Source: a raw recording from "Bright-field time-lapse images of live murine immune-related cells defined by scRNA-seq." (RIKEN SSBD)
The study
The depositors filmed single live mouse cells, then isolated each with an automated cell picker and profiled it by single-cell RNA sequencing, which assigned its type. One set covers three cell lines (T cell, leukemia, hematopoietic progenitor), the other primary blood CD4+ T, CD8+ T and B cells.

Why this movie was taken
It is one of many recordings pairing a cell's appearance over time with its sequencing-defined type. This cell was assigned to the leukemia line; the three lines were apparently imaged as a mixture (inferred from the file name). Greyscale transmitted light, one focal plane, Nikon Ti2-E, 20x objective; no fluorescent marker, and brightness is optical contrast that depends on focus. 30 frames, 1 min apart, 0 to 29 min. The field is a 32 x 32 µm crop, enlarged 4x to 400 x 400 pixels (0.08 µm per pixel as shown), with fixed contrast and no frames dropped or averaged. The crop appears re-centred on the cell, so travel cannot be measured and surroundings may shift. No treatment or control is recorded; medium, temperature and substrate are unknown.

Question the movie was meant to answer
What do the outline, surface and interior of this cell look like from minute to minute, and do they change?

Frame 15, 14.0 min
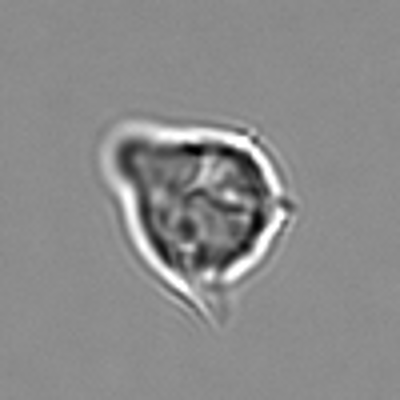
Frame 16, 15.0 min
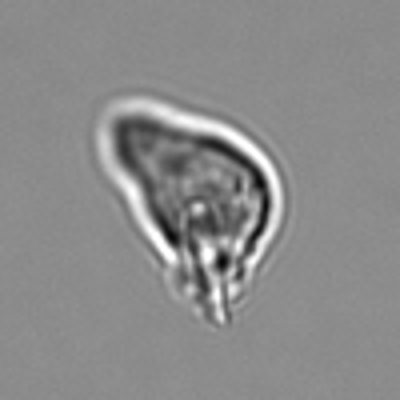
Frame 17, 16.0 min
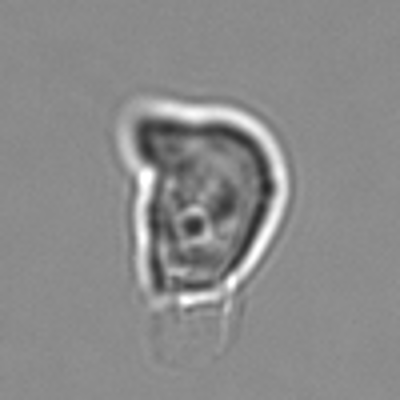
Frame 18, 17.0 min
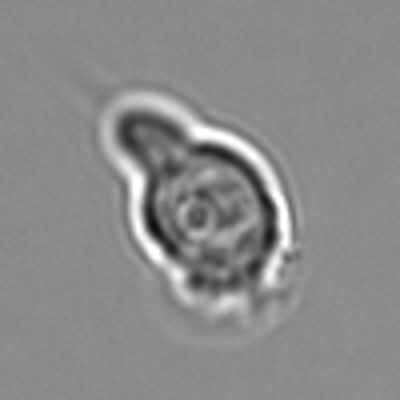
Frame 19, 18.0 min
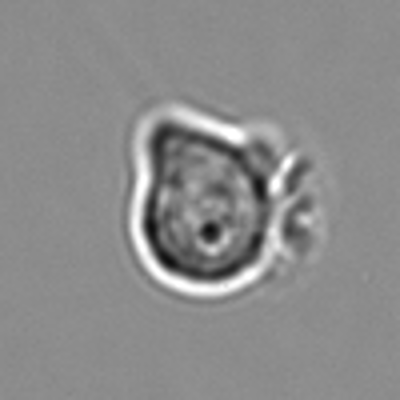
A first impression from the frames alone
The lobe appears to go in and out on alternate frames for about eight minutes, suggesting a rhythmic contraction at or faster than the sampling limit. The lobe end is a blunt corner at 14 min, a cone at 15, blunt at 16, a necked lobe at 17, blunt at 18, a lobe at 19, merged into a broad end at 20 and a cone at 21. After that it keeps its neck at 22, merges at 23 and re-extends at 24. The notes describe each step but not the regularity. In other blebbing or highly contractile cells the actomyosin cortex can oscillate, driving cytoplasm to and fro between compartments. A cycle of about 2 min, or a faster one aliased by 1-min sampling, would mean the lobe is a pressure-driven oscillator rather than a structure repeatedly built and dismantled at random. The frames show the alternation; the rhythm is inference, and a by-eye in/out call over few cycles can look periodic by chance.

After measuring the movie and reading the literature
A cell's lobe pulses, but rhythm is unproven
In one of six filmed cells, a mouse leukemia cell, a lasting lobe looks about 2 micrometres longer or shorter from minute to minute, but the seemingly regular beat cannot be told from irregular shape change, and tilting out of focus may add to it.

Three decisive tests could not be run: faster imaging, a z-stack and contractility inhibition. The rhythm test came out against the claim after correction, with limited power.

In the middle of the movie the cell is polarised: one end carries a smooth lobe or cone on the side of a faint strand, while the other throws out sheets and spikes that differ in every frame. The first reader saw the lobe go in and out on alternate minutes and proposed a contractile oscillator.

The projected length changes are real in this one cell. Measured beyond the largest circle fitting the body, the tip runs 2.8, 4.9, 3.1, 4.7, 2.1, 4.5 um from 14 to 19 min, against a segmentation spread of 0.05-0.21 um in those frames. The lobe shortens but does not vanish. After 19 min the steps shrink, and the next long frame falls on the opposite parity. Six of eleven claimed frames alternate cleanly.

Over the stated window the frame-to-frame correlation is -0.43 (p=0.11), parity p=0.44 and the periodogram p=0.44. Some uncorrected tests favour alternation: p=0.010 in a shorter window picked by eye, 0.046 for centroid-to-tip length, and 0.02-0.044 for turning points in wider windows. Allowing for choice of window gives p=0.12-0.31. Turning streaks as long occur in two of five other cells, neither with such a lobe. One of 20 control quadrants, in a T-line cell, alternated even more strongly, but only under some segmentation settings. The corrected test would catch an eleven-frame two-minute cycle of 1.2 um 84% of the time, but an eight-frame one only 48%, so a brief rhythm remains possible.

A single focal plane could have produced part of the effect. The tip is less sharp when longer (rho -0.65, p=0.03), as tilting would give, although changes in sharpness track changes in length poorly (-0.32, p=0.37). Pumping between body and lobe has no support: neither body radius nor front length moves strongly against it, though outlines do not measure volume.

The best reading is irregular extension and retraction of a persistent lobe, perhaps a uropod, undersampled and possibly exaggerated by tilt. Mechanism and rear identity are untested. No other opened movie (0 of 5) shows such a lobe in the frames viewed. The nearest known result is the ~100 s cycle of uropod retraction and front extension in mouse T cells (PMC9090490); leukemic B-cell lines also show uropods and restless protrusion (PMC9763939). The record is silent, and no paper for it was found. What is left as new is one further cell.

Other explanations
1) True cyclic contraction, about 100-130 s or a faster aliased cycle: about 13%. For: 6-frame alternation; uncorrected p values above; T cells have a ~100 s shape cycle (PMC9090490). Against: phase flip at frames 20-23; scan-corrected p=0.12-0.31. Weak power for short bouts keeps it alive.
2) Cytoplasm pumped between lobe and body, a subset of 1: about 4%. Lobe length versus body radius, frame-to-frame: -0.23, or -0.08 after removing the built-in subtraction; versus front length +0.29; area rises with length, +0.48. No strong opposite motion, though outlines are not volumes.
3) Tilt or movement of the lobe through the focal plane, changing projected length: about 20% as the main cause, and a likely contributor. For: tip sharpness falls as length rises (rho -0.65, p=0.03, n=11); dark-rim change follows length change (rho 0.65, p=0.04); lobe direction jumps at frame 21 (150 deg between 118 and 122). Against: sharpness change versus length change only -0.32 (p=0.37), halo 0.17 (p=0.61), direction change -0.24. A thicker or more tapered tip would also look blurrier. A z-stack would decide and is not available.
4) Segmentation, repeated frames, crop: <3%. Lengths are stable over 7 settings and measured within the cell; consecutive frames all differ. No frames were averaged or dropped; re-centring cannot change a within-cell length.

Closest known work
Nearest: PMC9090490 (opened at passages). Mouse CD8+ T cells in 3D matrix, light-sheet; shape oscillates about every 100 s, front-widening with uropod retraction alternating with forward extension. Same: mouse immune-lineage cell, one end shortening and extending on a 1-2 min scale. Different: fast 3D imaging, migrating primary T cells, demonstrated periodicity. Left as new: only one more cell, a leukemia line without recorded matrix, and no proven rhythm.
PMC9763939 (opened at passages): human B leukemia/lymphoma lines under agarose, with uropods in some and continuous protrusive activity that 'oscillates around the same spot' in others. Human, confined; no lobe period in the passages read.
PMC4275901 (opened at passages): suspended fibroblasts show irregular contractions, possibly slow oscillations, over minutes, blocked by blebbistatin. Different cell and geometry.
PMC2705188 (opened at search words only): only its reference list matched, citing Paluch 2005 and Pletjushkina 2001 on cortical shape oscillations, not opened.
PMC4709586, PMC7380942 (abstract openings only): non-periodic actomyosin droplet deformation; RhoGTPase oscillations at front and rear.

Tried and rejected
Could not be run: faster imaging, z-stack, myosin or ROCK inhibition, a reporter, truly blind human scoring (automatic segmentation stood in).
Tried: area beyond the circle (p=0.07), opening residues at two radii and concavity (no alternation, but uninformative when the lobe broadens without a neck), centroid-to-tip length, five windows; seven settings, four sectors; in/out coding, periodogram, correlations with front, area and direction; scan correction; scan power, five control cells, tip focus. A strong alternation in T-line other6 was followed up and found segmentation-dependent and unrelated to overall contrast (rho -0.17, p=0.38). Shuffle tests assume exchangeable frames.

